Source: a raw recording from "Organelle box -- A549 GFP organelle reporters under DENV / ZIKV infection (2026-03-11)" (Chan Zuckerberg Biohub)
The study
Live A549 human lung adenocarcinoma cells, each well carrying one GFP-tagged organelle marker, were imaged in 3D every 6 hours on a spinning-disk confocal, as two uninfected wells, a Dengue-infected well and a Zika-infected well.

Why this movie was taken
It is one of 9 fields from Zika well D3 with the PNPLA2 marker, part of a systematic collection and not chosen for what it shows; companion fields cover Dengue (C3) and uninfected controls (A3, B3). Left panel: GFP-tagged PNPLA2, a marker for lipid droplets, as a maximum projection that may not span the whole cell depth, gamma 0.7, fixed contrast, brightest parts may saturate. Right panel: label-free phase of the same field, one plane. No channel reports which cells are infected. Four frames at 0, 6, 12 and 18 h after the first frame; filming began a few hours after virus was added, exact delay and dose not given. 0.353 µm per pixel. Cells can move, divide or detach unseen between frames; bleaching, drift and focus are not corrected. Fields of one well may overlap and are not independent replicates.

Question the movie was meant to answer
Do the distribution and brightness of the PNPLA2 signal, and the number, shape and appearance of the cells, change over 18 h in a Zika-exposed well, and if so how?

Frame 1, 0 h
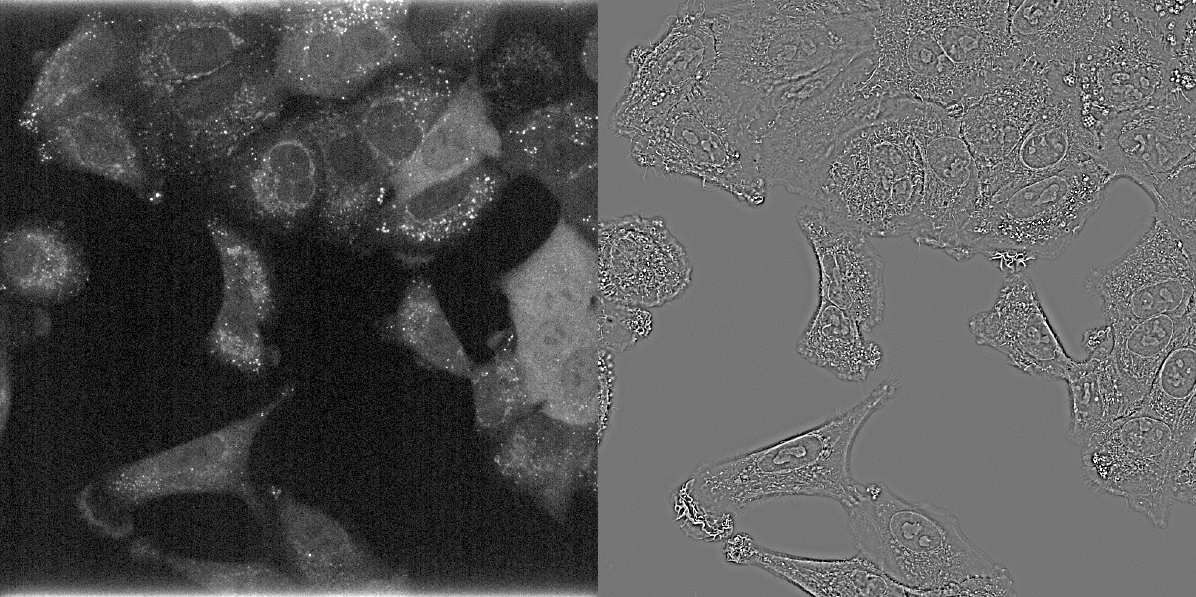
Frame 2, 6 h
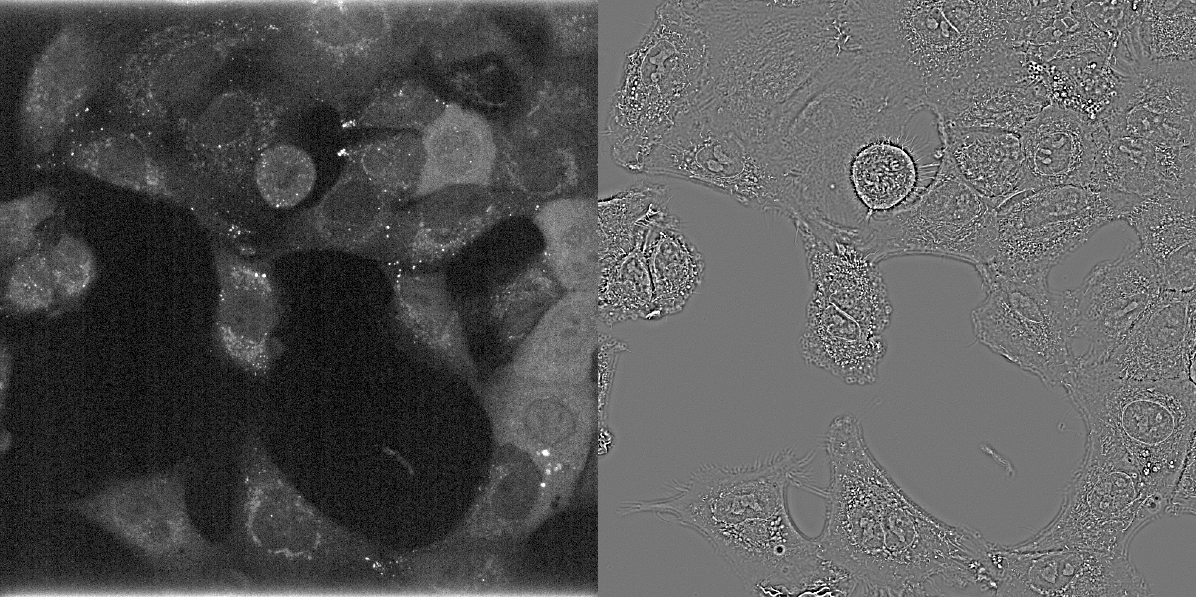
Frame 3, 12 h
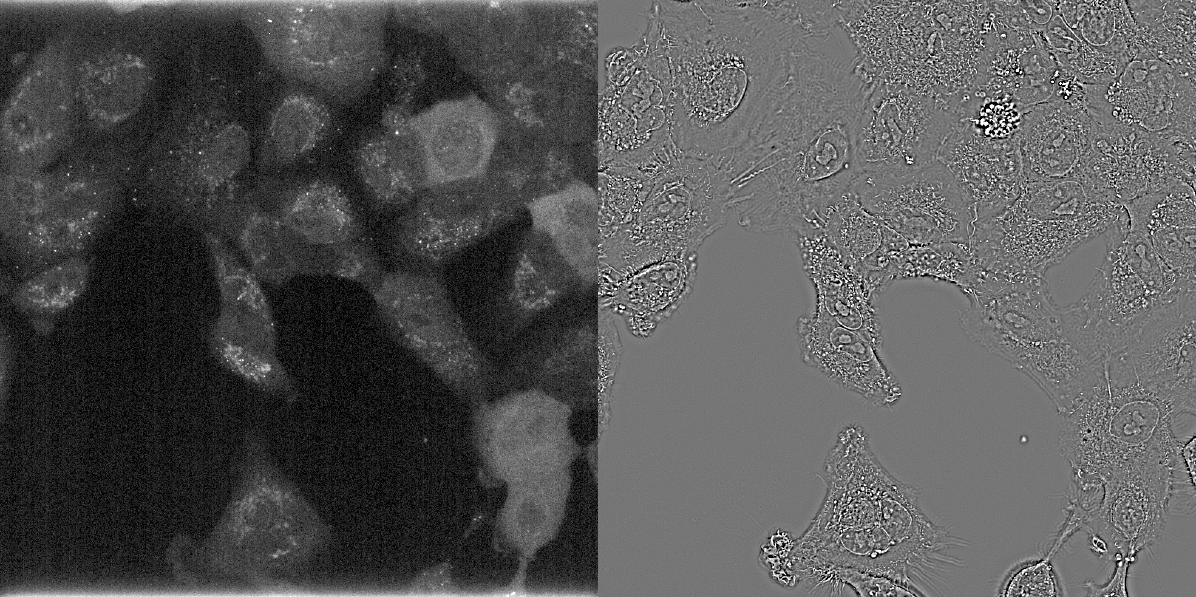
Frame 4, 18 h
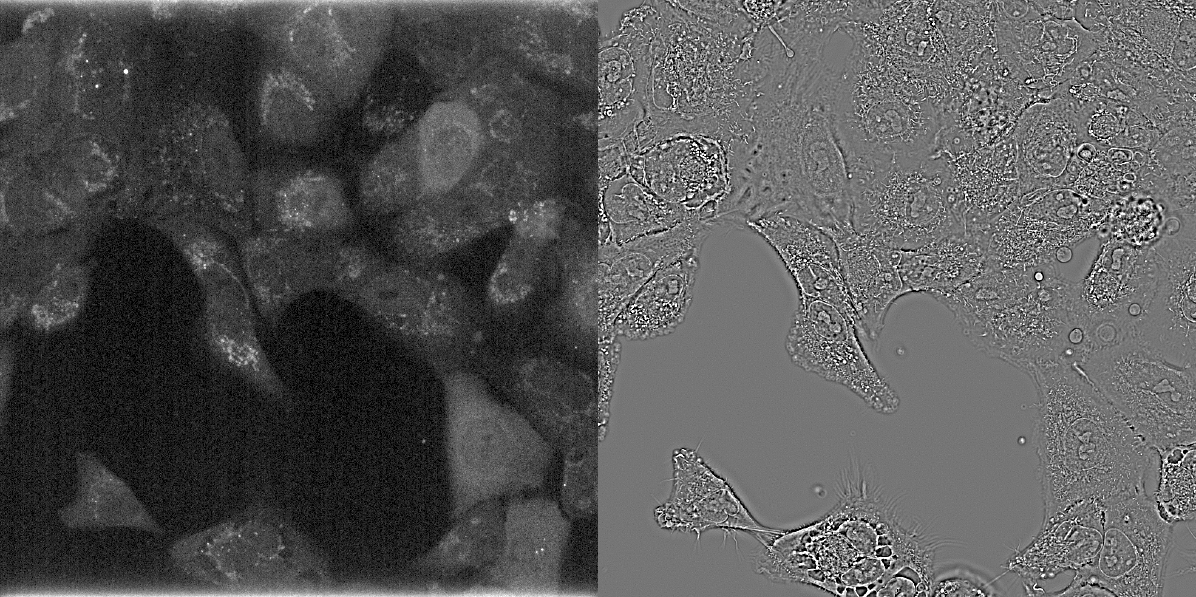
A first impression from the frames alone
Bright PNPLA2 puncta are lost, and peripheral ones are depleted most by 12 h. Frames: many cells hold bright scattered or peripheral puncta at 0 h but fewer, mostly perinuclear ones at 12-18 h. Earlier measurements give a fall from about 18 to 6 per 1000 µm², beyond the early drop in the uninfected fields examined. Inference: lipolysis or lipophagy may remove peripheral droplets, transport may gather them, or PNPLA2 may leave droplets that remain.

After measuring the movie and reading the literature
Fat-droplet marker spots vanish in virus-exposed cells
Over 18 hours, four of four filmed fields from wells given Zika or Dengue virus lost about 70 to 85% of the bright spots per cell area of a tagged fat-digesting enzyme that sits on fat droplets, and the thin outer parts of the cells were emptied most from 12 hours, while two of two uninfected fields kept about 70%.

The test that would settle the mechanism, a lipid dye with an infection marker in replicate wells, cannot be run on these data. What follows is a marker result from one well per virus.

PNPLA2 (ATGL) is the lipase that starts triglyceride breakdown, and its GFP fusion marks lipid droplets as sharp spots. At 0 h cells in this Zika well carry many, including strings in thin outer lamellae; by 12-18 h most are gone and the remaining signal is diffuse or softly perinuclear.

The fall is real: 17.4, 8.8, 6.2 and 5.1 spots per 1000 µm² at 0, 6, 12 and 18 h. It survives a stricter threshold and local background normalisation, and synthetic spots were recovered at 96-99% in every frame. Spot width rose at 18 h here and in ZIKV_4, but stayed flat in ZIKV_2 and DENV_1, which lost as much. A maximum projection could hide droplets that left its depth; that is untested.

Four of four virus-well fields kept 15-29% of their spot density at 18 h; two of two uninfected fields kept 67-71%. Absolute counts fell only in the virus wells; in uninfected fields much of the density fall reflects added cell area. The loss is not Zika-specific.

Thin areas lost more than the whole field at 12 and 18 h in four of four virus-well fields, but not at 6 h in three of four, so the periphery is emptied most rather than first. Radial distances agree at 12 h in the main field and are weaker at 18 h, when 38% of detections still lie beyond 15 µm.

Simple gathering fails, because near-nuclear density also fell (16.6 to 7.0). In the one cell followed, coarse phase granules lay at the GFP spots at 0 h and by eye were gone at 6 h, while weaker GFP spots persisted. This favours loss of droplets. Against it, phase contrast in that cell recovered by 18 h and field-wide phase granules did not fall, an insensitive count. PNPLA2 leaving persistent droplets therefore remains a live rival, and a well effect is not excluded.

The direction is known: Zika reduces droplet number in Huh-7 at 24 h (PMC7381349) and shrinks droplets through lipophagy (PMC9667116), though neural cells do the reverse (PMC9992922). The record has no paper. Left as new is the live PNPLA2 time course in A549, similar in one Dengue and one Zika well, with thin areas emptied most. I judge it a solid observation and a new case of a known kind.

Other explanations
1. PNPLA2-GFP leaves droplets that persist (displacement, or retention on ER). About 0.25. For: whole-cell GFP falls only modestly; reticular or rim-like perinuclear signal at 12-18 h; field-wide phase granules do not fall. Against: by eye the coarse granules vanish with the GFP in the one followed cell.
2. A well or handling difference not caused by infection (medium, serum, mock inoculum, density). About 0.17. For: one well per virus; no documented mock treatment. Against: the Dengue and Zika wells agree and the two uninfected wells agree; B3 grows as dense (mask 0.52 to 0.78) without comparable loss.
3. Transport towards the nucleus as the sole cause. About 0.03. For: thin areas depleted most; larger perinuclear spots in one ZIKV_4 cell. Against: near-nuclear density also falls in the main field. May contribute.
4. Blur, bleaching, saturation, or cells rounding or thickening so that droplets leave the projected depth. About 0.05. For: spot width rises at 18 h in the main field and ZIKV_4; depth cannot be tested from a maximum projection. Against: flat width in ZIKV_2 and DENV_1, 96-99% synthetic recovery, same imaging in uninfected wells.

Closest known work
PMC7381349 (opened), the nearest: Zika lowers lipid-droplet number per cell in Huh-7 at 24 h, LipidTox with E-protein staining; it reviews conflicting Dengue reports. Same: fewer droplets within about a day. Differs: hepatoma, fixed, single time, lipid dye, no PNPLA2, no radial analysis. Left as new: a live PNPLA2-GFP time course in A549, shared by one Zika and one Dengue well, with thin areas depleted most.
PMC9667116 (opened): Zika induces AMPK-ULK1 lipophagy in Huh7; smaller droplets, less triglyceride; ATGL (PNPLA2) mRNA up, protein unchanged. Differs: cell type, no localisation time course.
PMC10171163 (opened, passages): Aup1/Ube2g2-dependent lipophagy in Dengue and Zika; mechanism only, no PNPLA2 tracking seen.
PMC9992922 (opened, passages): the opposite, droplet accumulation and lower ATGL in neural cells at 48 h.
PMC11377701 (opened, passages): abstract states that Dengue degrades droplets.
PMC12645520 (abstract only): cholesteryl-ester droplets in flavivirus infection. PMC7316345 (abstract only): ATGL mobilises droplets in hepatitis C infection.
No paper was found imaging PNPLA2 live in Zika- or Dengue-exposed A549 cells.

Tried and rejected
Thresholds of 10-30 units were too near the noise; replaced by 40, 60 and background-relative thresholds with synthetic recovery. Averaged phase patches at spots change sign and ring pattern between frames; not usable to say whether lipid remains (its z-scores are invalid, infinite standard deviation). Field-wide phase granules did not separate wells. The claim that the periphery goes first was rejected: at 6 h thin areas lost less than or as much as the whole field in 3 of 4 virus-well fields. Folder 'other3', present but not opened by me and so unlabelled, was measured (23.7, 11.2, 7.5, 9.3) and left out of the counts; it rises again at 18 h. Thin-area density in A3 dipped to 2.5 at 6 h before returning to 6.5. ZIKV_6, DENV_4 and the other two controls were not opened (limit reached). Radial distances were marked by hand in two movies only.

